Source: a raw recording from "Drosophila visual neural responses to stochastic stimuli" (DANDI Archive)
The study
The authors alter ion channel expression in single cell types of the fly motion-detection circuit and ask how the timing of excitatory and inhibitory inputs relates to the speed tuning of the direction-selective cells T4 (light edges) and T5 (dark edges).

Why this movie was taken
It is one of many recordings of T4 and T5 in living flies that viewed visual stimuli. By its label (T4T5_GC6f_Mi4) this female is a genetic control: Mi4 driver, no manipulation. Mi4 is an inhibitory input to T4. Two-photon imaging (930 nm) of GCaMP6f, brighter when calcium rises. Left: fluorescence, fixed contrast. Right: dF/F against each pixel's 25th percentile in the clip, from -34.9% (black) to +415.2% (white), dim pixels damped. The clip covers 0 to 59.69 s, the start of a longer recording; each of 195 frames averages 4 raw frames (about 0.31 s, taking 13 Hz as the rate), so faster events are blurred. Scale and stimulus times are not stored. Frames appear already motion-corrected, so black margins, jumps and false changes at edges are possible; horizontal stripes or uniform flicker are probably stray stimulus light. Bleaching is uncorrected. The clip was not chosen for its content and may be uneventful.

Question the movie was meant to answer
Does calcium in T4 and T5 change over this minute in a control fly, and if so where, when and for how long?

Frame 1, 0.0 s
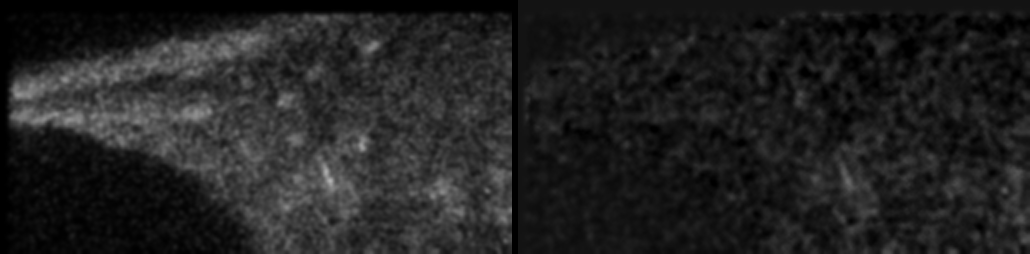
T4 and T5 are the fly's first direction-selective neurons. T4 dendrites in medulla layer 10 read light edges and T5 dendrites in the first lobula layer read dark edges; the axons of both end in four lobula plate layers, one per cardinal direction of motion (PMC5582866). From other work, each T4 cell combines excitation (chiefly Mi1 and Tm3) with offset, differently timed inputs, including GABAergic inhibition from Mi4 (PMC5435463, PMC7069908), so that motion one way depolarises it and opens calcium channels, while the opposite way is suppressed. The study alters channels in single cell types to shift that timing and ask how speed tuning follows; this fly, carrying the Mi4 driver alone, shows the unaltered circuit.

GCaMP6f outlines a dense neuropil that tapers to a point, where two brighter bands converge. The bands could be dendritic layers, perhaps medulla layer 10 above and the first lobula layer along the rounded dark area, with lobula plate terminals on the broad side, or two layers of terminals; one frame cannot decide or separate T4 from T5. Fluorescence sits modestly, about 15 to 25%, above baseline without a sharp pattern. One thin, neurite-like streak and the patch beside it stand out a little, perhaps a few active processes. Bright spots without matching dF/F probably hold more indicator or steadily higher calcium.

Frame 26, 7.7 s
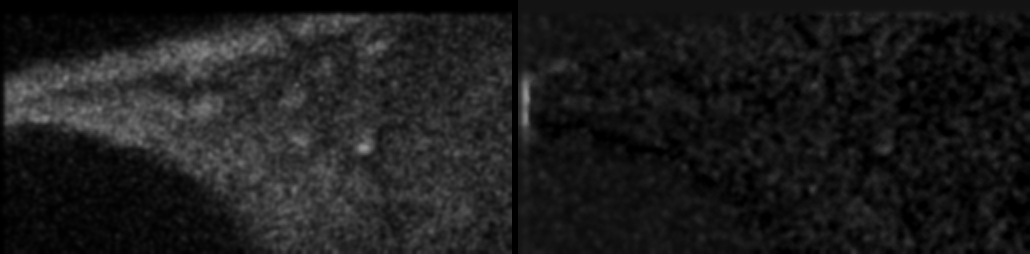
T4 and T5 settle to resting calcium after a weak, general elevation at the start. Both bands and the broad neuropil rise together to about 35 to 40% above rest at 0.3 s and fade over roughly 2 s, while the dark area hardly changes, so stray light is not the cause. The cells may be recovering from excitation when the recording began, although a focal-plane change could contribute. Thereafter no layer or wider region rises. That is what direction-selective cells should do without effective motion: from other work, excitation and inhibition (for T4 including Mi4) leave little net depolarisation, so few calcium channels open. Stimulus times are unknown, so a silent circuit and an unstimulated one look alike here.

The neurite-like streak blurs into the broader patch at 0.3 s and both are gone by 1.2 s, within this general decline, so a brief calcium transient is possible, but the process may also have left the focal plane. One compact spot, perhaps a terminal or varicosity, dims at 3.7 s and recovers by 5.2 s with little dF/F change, more likely movement than signalling. The bright rim at the tapered tip and the dark line along the tissue border are motion effects, not calcium.

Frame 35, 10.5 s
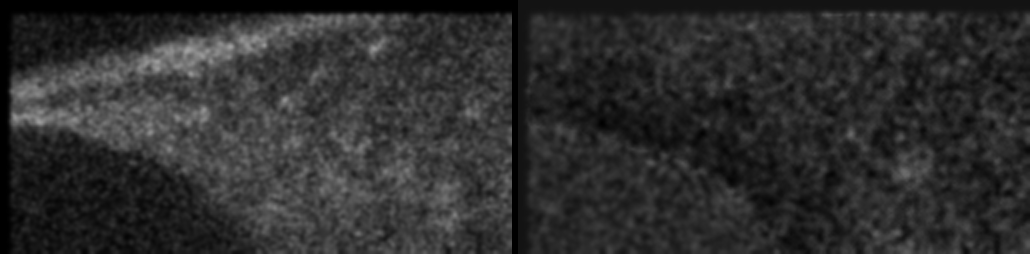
The first T4/T5 calcium rises begin, weakly, as the fly's view brightens. From about 8.5 s dF/F lifts across the field, including the dark area outside the neuropil, where the signal nearly triples by 10.5 s. Calcium cannot explain a rise where there is little indicator; stray light from the stimulus screen probably can. It climbs gradually over 2 s, as a bright edge filling the screen would make it do, though a slow brightening would look the same. With that light allowed for, the upper band stands about 25% above rest at 10.2 s and 34% at 10.5 s, while the lower band stays flat, so some cells of one layer are probably starting to admit calcium.

A small patch within the broad neuropil also rises from 9.8 s and is strongest at 10.5 s. It could be a few T4 or T5 processes receiving enough excitation to open calcium channels; building over three successive time points favours this, though it is faint and the tissue shifts slightly. The compact spot, still visible at 9.8 s, is nearly gone by 10.5 s, and the false rim at the tapered tip vanishes too, so those changes are more likely movement.

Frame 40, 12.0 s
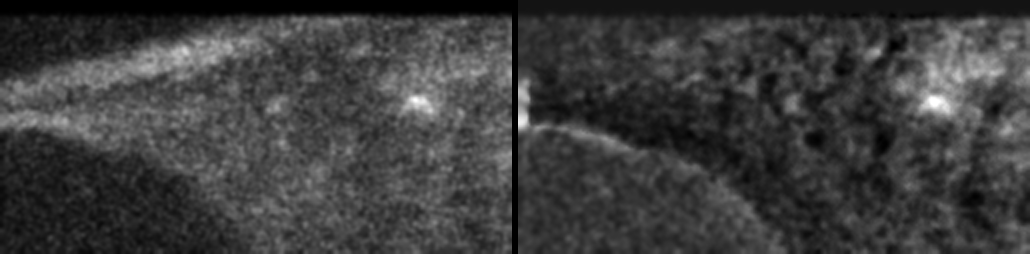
T4 and T5 now show strong local calcium rises in two places, overlapping in time. The upper band, already faintly raised, climbs by 10.8 s, peaks near 11.1 s at about 90% above rest and still holds some three quarters of that at 12.0 s. As it declines, processes at the far edge of the broad neuropil, away from the tapered tip, begin to rise at 11.4 s. By 12.0 s they form a wide patch, farther in from the edge, with one intense spot, perhaps a terminal or varicosity. The faint patch of 10.5 s fades by 11.1 s, as a brief transient would.

Stray light is still climbing, while the lower band stays silent. A bright edge sweeping the screen could do this, driving T4 dendrites in one layer and terminals elsewhere as neighbouring columns are excited in turn; without stimulus times this is a guess. Both rises appear in raw fluorescence, and the second starts before the larger shift at 12.0 s that lights the tissue border, so calcium is likely. That shift may still exaggerate the intense spot.

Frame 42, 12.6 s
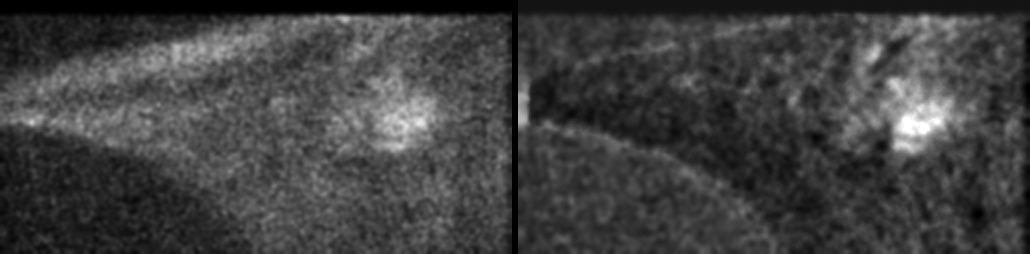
A group of neighbouring T4/T5 processes goes through a strong calcium transient. The intense spot of 12.0 s grows by 12.3 s into a broad cluster that reaches the top of the dF/F range (about 415%), then weakens by 12.6 s. The upper band is still raised, about 55% above rest and slowly falling, and a new patch near the upper image margin brightens at 12.3 and 12.6 s; the lower band and tip stay near baseline. The spot was therefore probably the first part of a multi-process response rather than one varicosity. Its size and brightness in raw fluorescence make tissue movement an inadequate explanation, though the faint rims along the borders are motion effects.

The activity also moves: the patch at the far side fades as the cluster shifts toward the tapered tip and away from the upper band, and adjacent processes on that side rise modestly, while a small landmark spot nearby barely moves. Sequential excitation of neighbouring columns by a moving edge would produce this, each group's calcium falling as its depolarisation ends, but without stimulus times that remains a guess, as does whether T4 or T5 responds.

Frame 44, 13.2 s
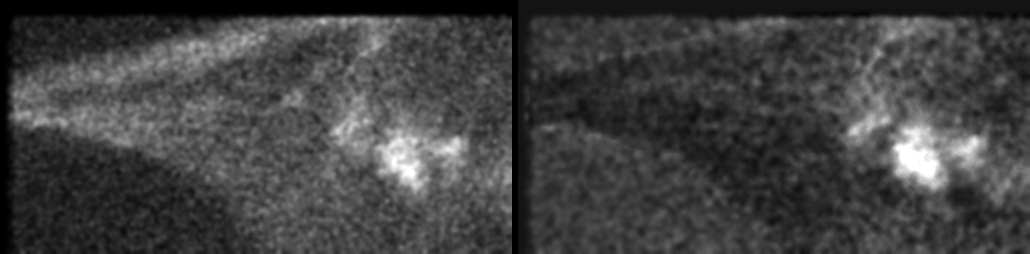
The T4/T5 response does not end but recruits more processes. At 12.9 s the central cluster's bright part shrinks to a small core while separate patches rise on both sides of it, one toward the tapered tip and others toward the far side, forming a broken row across the neuropil. By 13.2 s the centre is large and again at the top of the dF/F range, with its brightest part farther from the upper band. A small landmark spot nearby does not move that way, so displacement alone cannot explain this; different processes are probably active, although a change of focal plane could add to it.

A row of neighbouring columns excited together, with its centre advancing sideways, would fit a moving edge crossing their receptive fields, but that is a guess without stimulus times. The rise on both sides argues against a simple progression toward the tip. The patch at the upper image margin also holds about 110% above rest, broad enough and bright enough in raw fluorescence to be calcium in processes partly out of view. The upper band is only weakly raised and the tip stays near baseline, so calcium entry remains local.

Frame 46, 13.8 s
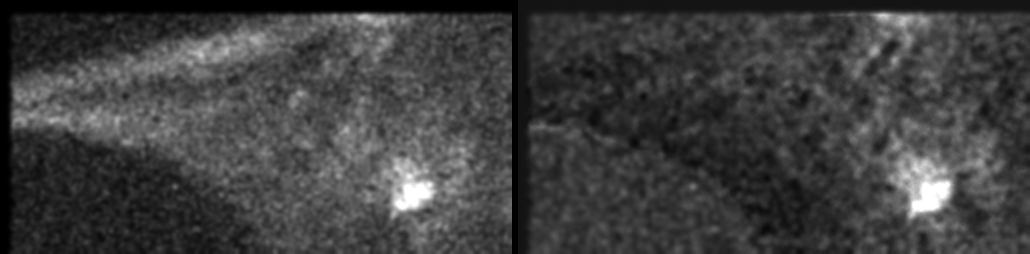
The T4/T5 response narrows while its most active processes keep shifting away from the upper band. At 13.5 s the central cluster gains calcium along its leading side as its trailing side dims. By 13.8 s only a compact, saturated core remains at the leading end, with a weak halo behind it, probably calcium still being cleared or GCaMP6f still unbinding it. The flanking groups switch off in turn: the far-side one is already fading at 13.5 s, and the one toward the tapered tip, still active then, is nearly gone at 13.8 s.

The landmark spot barely moves, which strengthens the case that different processes take over rather than one cluster being displaced. Successive columns excited by a moving edge could do this, though that remains a guess; the stray light, which climbed as the response spread, has now stopped rising. The core's abrupt borders may partly reflect frame-to-frame movement. The patch at the upper image margin has stayed near 120% above rest since 12.6 s and reaches into the tissue, so it is probably calcium rather than an edge effect. The upper band is only slightly raised and the tip stays near baseline.

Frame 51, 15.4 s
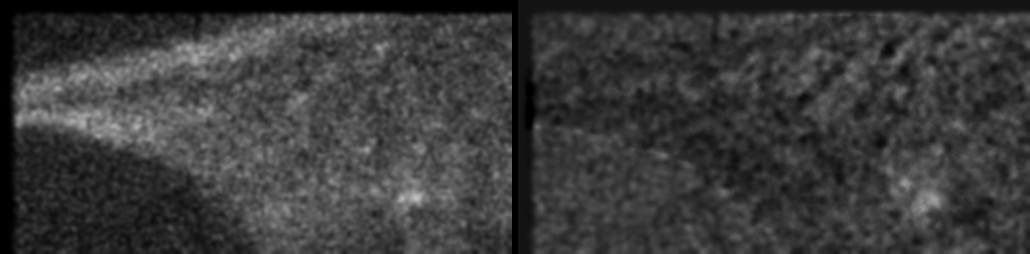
The T4/T5 response is ending: calcium entry stops outpacing clearance, and no new large group takes over inside the field. The compact core is still saturated at 13.8 s, drops clearly by 14.2 s, shrinks to a small bright part by 14.5 s and is only weakly raised at 14.8 s. This fast fall, visible in raw fluorescence too, fits calcium being pumped out as depolarisation ends, with GCaMP6f unbinding adding some lag. A faint remainder lasts to 15.4 s; its brief sharpening at 15.1 s is too small to call a second response.

One last group does join: processes just beyond the core, farther still from the upper band, rise modestly at 14.2 and 14.5 s and are gone by 14.8 s. They extend the earlier direction of travel to the image border, so activity may have continued out of view. A moving edge leaving these cells' receptive fields would explain this, but that remains a guess. The main response thus lasted roughly 3 s, far longer than its brightness at any one site.

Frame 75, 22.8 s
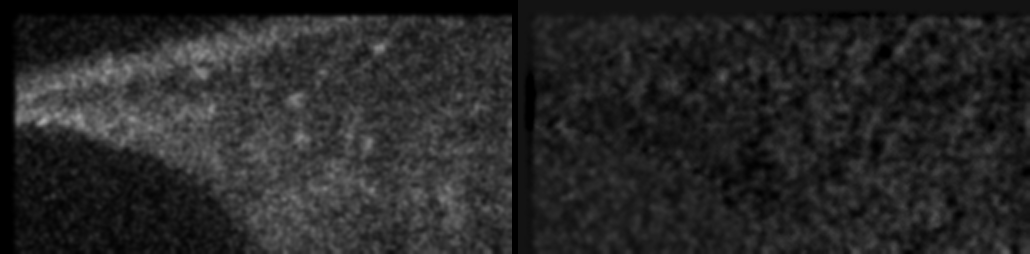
The last active T4/T5 processes return to rest, and no new group takes over. At the core's site a small cluster stays raised in both raw fluorescence and dF/F, looks somewhat stronger at 16.6 s, weakens by 17.8 s and is gone by 19.4 s. Calcium leaves GCaMP6f at about 1 to 5 per second at 20 °C (PMC5138832), a half-time of 0.1 to 0.7 s, so these processes probably kept admitting a little calcium, through residual depolarisation or weak renewed input, although slow clearance could also contribute. The tail thus outlasts the main response by several seconds.

From about 21.5 s dF/F falls across the field, including the dark area with little indicator, and by 22.8 s the stray light has lost more than half of its earlier rise. Stimulus light dimming explains this better than calcium. T4/T5 were strongly active while that light was climbing, from about 10 to 14 s, and largely quiet in the steady brightness that followed, as expected if a moving edge, not light itself, drives them; the stimulus itself is not recorded. Small bright spots without matching dF/F are probably indicator-rich processes.

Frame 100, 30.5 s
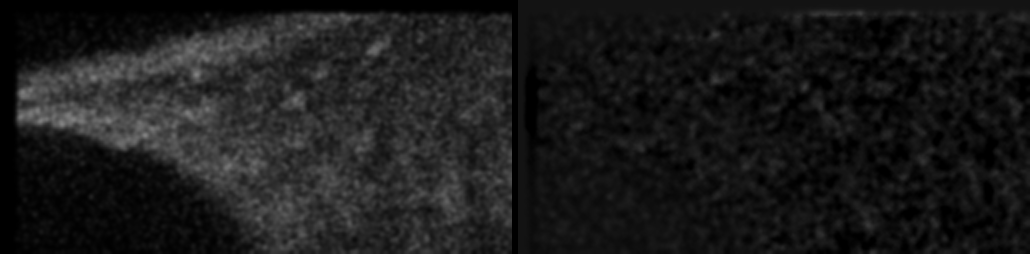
T4 and T5 give a second response, which sweeps along two paths at once. At 23.7 s calcium is suddenly high in the lower band near the tapered tip, quiet until now, and a thin strand lights up toward the far upper corner. From there the lower band's activity travels away from the tip along the tissue border until about 25.8 s. Meanwhile a strong group appears at the far upper corner at 24.0 s, spreads inward by 24.6 s and then shifts away from the upper band until 25.8 s, the direction taken by the first response and through much the same strip. The strand is gone by 24.9 s. A weak excess lingers in the lower band to about 28 s, and by 29.2 s the tissue is at rest.

Raw fluorescence agrees, and the activity moves far more than the tissue. The stray light is falling throughout, while the upper band, active when it rose, stays silent. A dark edge following the earlier bright one would do this: the lower band would hold T5 dendrites in the first lobula layer, the strand their axons and the far groups their terminals. This is an inference without stimulus records. The rim at the tip is a motion effect.

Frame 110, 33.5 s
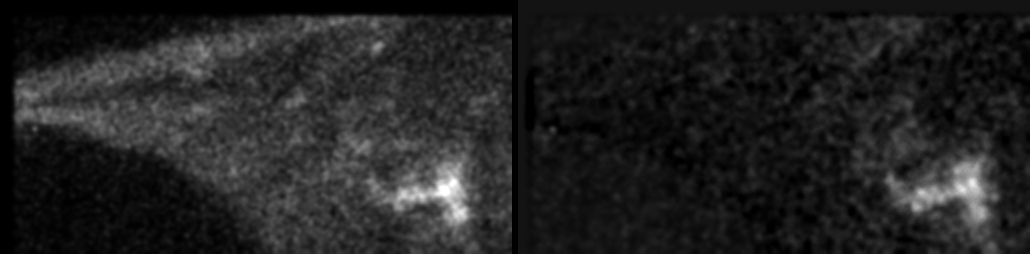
T4 and T5 begin a third, strong response after resting until about 32 s, and this time activity travels the opposite way. Processes at the lower image border rise barely at 32.6 s and clearly at 32.9 s. By 33.5 s they have dimmed while a larger branched group, farther in and nearer the upper band, is intensely active, with one arm reaching toward the tapered tip and a weak halo ahead of it.

The raw fluorescence brightens too, and landmark spots move far less than the activity, so successive processes are probably opening calcium channels; small tissue shifts explain the dark line along the border. The main response near 12 to 15 s left through this border, so a reversed edge sweeping neighbouring columns would fit, but stimulus direction is unknown and activity may have begun out of view. The branched outline could be several cells' processes together. The tip and lower band stay near baseline, so calcium entry is again local.

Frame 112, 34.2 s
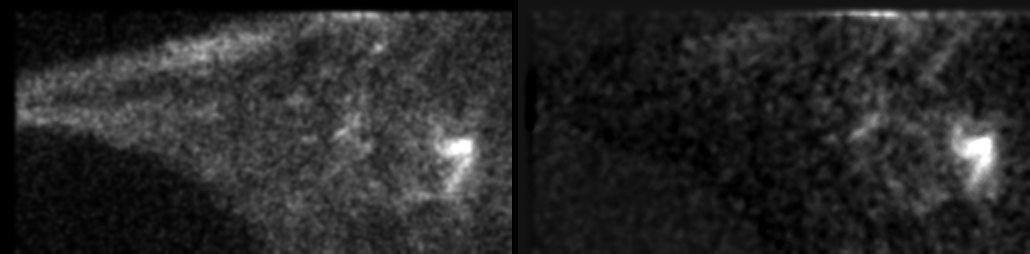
The third T4/T5 response keeps advancing toward the upper band as one group of processes takes over from another. The arm reaching toward the tapered tip dims by 33.8 s and is nearly gone by 34.2 s. Meanwhile the main group gains calcium along its leading side, then tightens into a hooked core at the top of the dF/F range, with a fading tail behind it, probably calcium still being cleared. The small landmark spot barely moves, so displacement cannot explain this advance.

A short process nearer the tip, ahead of the old arm, rises weakly and persists through both later time points. It suggests a broader active front, much weaker there, as if those cells receive less net excitation. The upper band is starting to respond as well: about 30% above rest at 33.8 s and 40% at 34.2 s, with a stronger patch near the upper image margin, roughly doubled, beneath a thin bright line that is only a motion effect. Stray light begins to climb at the same time, as it did when this band was active before, and the lower band is silent. A bright edge exciting neighbouring columns in turn, and hence T4, would fit, still a guess.

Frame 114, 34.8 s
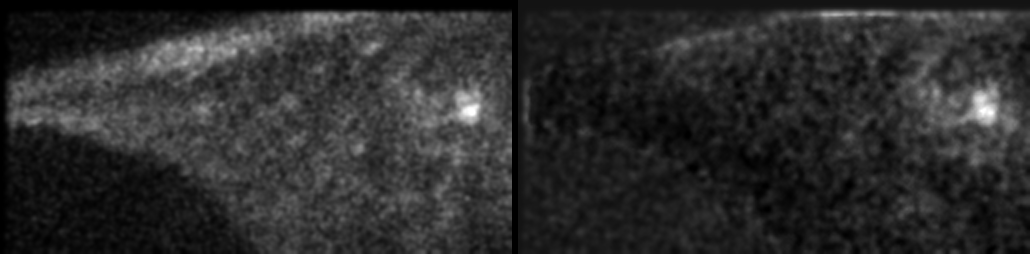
The third T4/T5 response passes to another group of processes, nearer the upper band. The hooked core falls sharply by 34.5 s, while a weak patch appears on its leading side. By 34.8 s that area holds a compact, two-lobed cluster with strong calcium, and the old site has lost most of its signal. A thin process joins the cluster from the side facing the tapered tip, and a weak, broad halo there suggests less excited neighbours. The landmark spot shows no matching shift, so calcium channels are probably opening in new processes as the previous group's calcium clears, as a moving edge could cause.

The core loses about 40% by 34.5 s and three quarters by 34.8 s, a half-time near 0.3 s that GCaMP6f can follow (PMC5138832), so entry there has probably stopped. A patch behind the core brightens only at 34.5 s, which could be a focal-plane change. The short process nearer the tip is now gone. The upper band keeps gaining calcium, to about 60% above rest at 34.8 s; its thin outer rim is a motion effect, but the rise across its width is not. The tip remains near baseline.

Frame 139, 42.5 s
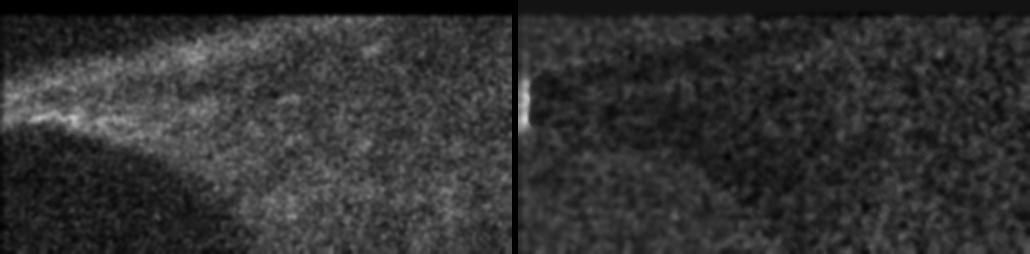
The third T4/T5 response runs out of the far neuropil, peaks in the upper band and ends. The two-lobed cluster grows at 35.1 s, moves on to the far image edge by 35.4 and 35.7 s and is gone at 36.0 s, completing the advance toward the upper band. That band itself peaks at 35.4 s at about 100% above rest, in raw fluorescence too; the part nearer the upper image margin stays raised until about 37.8 s. This is the band's second clear response and, like the first, it comes while stray light is climbing, with the lower band silent. T4 dendrites in medulla layer 10 driven by a bright edge would explain this, still a guess.

At 36.0 and 36.3 s a small, branched group lights up far from the upper band. It lies at the site where the first response left its long tail, so the same processes may be weakly excited again, though a focal-plane shift could contribute. By 38.8 s no local activity remains and the stray light has levelled off; rest lasts to 42.5 s. Steady light thus does not drive these cells. The tip's bright rim is a motion edge effect, and the lower band's raw brightening there lacks matching dF/F.

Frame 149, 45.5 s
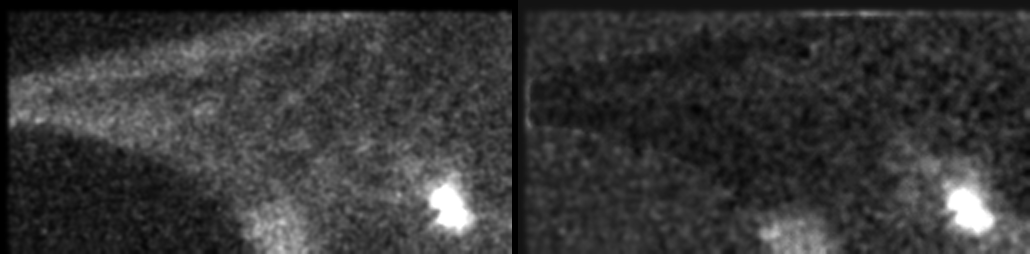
T4 and T5 stay at rest until at least 44.9 s, then begin a fourth response in two separate places. By 45.5 s, processes toward the far side of the neuropil, near the lower image border, form a compact cluster at the top of the dF/F range; it was already clear at 45.2 s. A second group at that border, beside the dark area where the lower band leaves the image, rises more weakly. Both brighten in raw fluorescence, far more than the small tissue shift at 45.5 s could explain, so calcium channels have probably opened within about 0.6 s.

A weak halo extends from the cluster into the neuropil, perhaps less excited neighbours. The lower band was last active together with a far-side group, in the second response. The pair may therefore be dendrites and terminals of the same T5 columns, though two parts of one long edge would look alike, and no direction of travel is clear yet. The stray light has been steady since about 38.8 s with no response, fitting a need for motion rather than light. The upper band and tip remain near baseline; the bright line at the upper margin is a motion edge effect.

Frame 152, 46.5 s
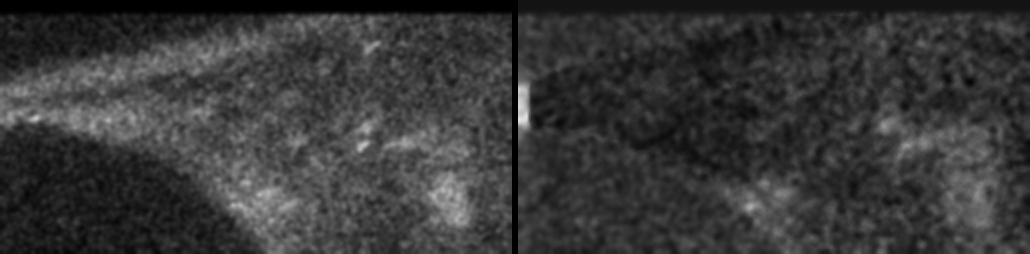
The fourth T4/T5 response spreads inward at low strength while its strongest calcium clears. The far-side cluster stays at the top of the dF/F range at 45.8 s but narrows, then falls by 46.2 s and holds about a third of its peak at 46.5 s. Depolarisation there has probably ended: the loss, with a half-time of about 0.5 s, is what GCaMP6f unbinding allows (PMC5138832), and needs no change of focal plane, although small bright spots that appear in raw fluorescence may be coming into focus.

Processes on the cluster's upper-band side rise weakly at 45.8 s, and with a thin chain reaching toward the tapered tip they remain raised to 46.5 s. The second group outlasts the main peak: its active part shifts along the tissue border toward the tip, further than the tissue itself moves, is still clear at 46.2 s and fades by 46.5 s. Both groups thus advance away from the lower image border, as the third response at first did; a similar moving edge is a guess. The tip's bright rim is a motion edge effect.

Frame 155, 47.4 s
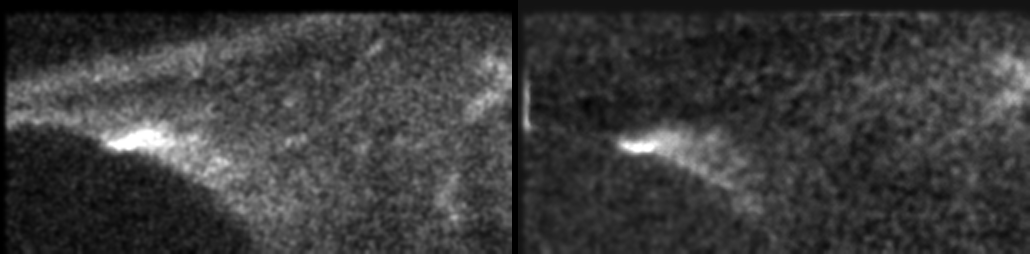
The fourth T4/T5 response has not ended: calcium entry passes to new processes along the tissue border, toward the tapered tip. The border group, which I described as fading at 46.5 s, is strong again by 46.8 s and farther along, then weaker and more spread out at 47.1 s. By 47.4 s a compact part of the lower band is at the top of the dF/F range, trailing a weaker tail that is probably calcium still being cleared. The raw fluorescence matches, and the tissue shifts far less than the activity does.

On the far side, the original cluster is nearly at rest, while a separate patch nearer the upper band rises at 47.1 s and extends farther that way by 47.4 s, partly out of view. Weak activity ahead of the old cluster precedes it. Both groups therefore keep advancing away from the lower image border, which would suit one long edge exciting successive columns, still a guess. The dip at 47.1 s could be a gap between groups or a focal-plane change. The upper band and extreme tip stay near baseline.

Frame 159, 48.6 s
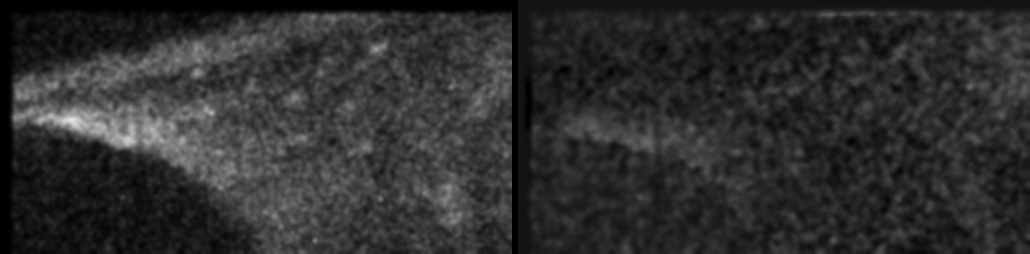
The fourth T4/T5 response makes its last advance along the lower band and then declines. The compact group beside the tissue border dims by 47.7 s as processes nearer the tapered tip gain just as much calcium. By 48.0 s the activity is a long, weaker strip whose brightest part lies closest to the tip. The strip fades by 48.3 s, but at 48.6 s the part near the tip still stands about 60% above rest. From 48.0 s the leading groups are weaker, perhaps because those cells receive less net excitation or fewer active processes lie in the focal plane.

The tissue shifts only slightly, so displacement does not explain the advance. Along this band the second response ran from the tip outward and this one runs the opposite way; both came as stray light fell, and here it has been falling since about 46.5 s. A layer active for both directions but only one sign of light change suits T5 dendrites in the first lobula layer, driven by dark edges, better than a lobula plate layer serving one direction; this is an inference. On the far side, the patch weakens by 47.7 s and leaves only a faint remnant. Much of the band's brightness at 48.6 s is probably calcium still being cleared.

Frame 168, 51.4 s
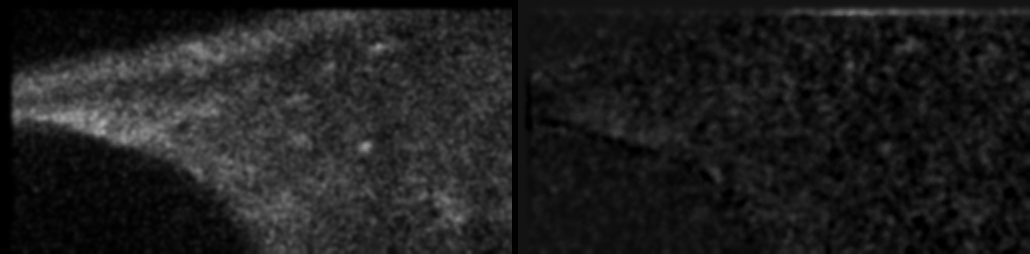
T4 and T5 fall toward rest, and no new group takes over. The calcium left in the lower band after the fourth response declines slowly: along its middle part it stands about 60% above rest at 49.5 s and 40% at 51.4 s, while the faint far-side remnant is almost lost. The same band kept a weak excess for some seconds after the second response too. GCaMP6f unbinds faster than this, so these processes probably clear calcium slowly or receive a little continued input; the strong response that began near 45 s is over. The thin line along the tissue border at 49.2, 49.5 and 51.1 s is not a renewed response: it follows the whole edge and turns dark at 51.4 s, as small tissue shifts would cause. Compact spots that sharpen in raw fluorescence have no matching dF/F, so they are probably indicator-rich varicosities moving into focus.

The dF/F also sinks across the field, including the dark area with little indicator, so stray stimulus light has kept dimming and reaches its low level near 50.8 s. As near 22 to 26 s, a gradual fall in light accompanied a strong lower-band response, which fits a dark edge moving over the screen.

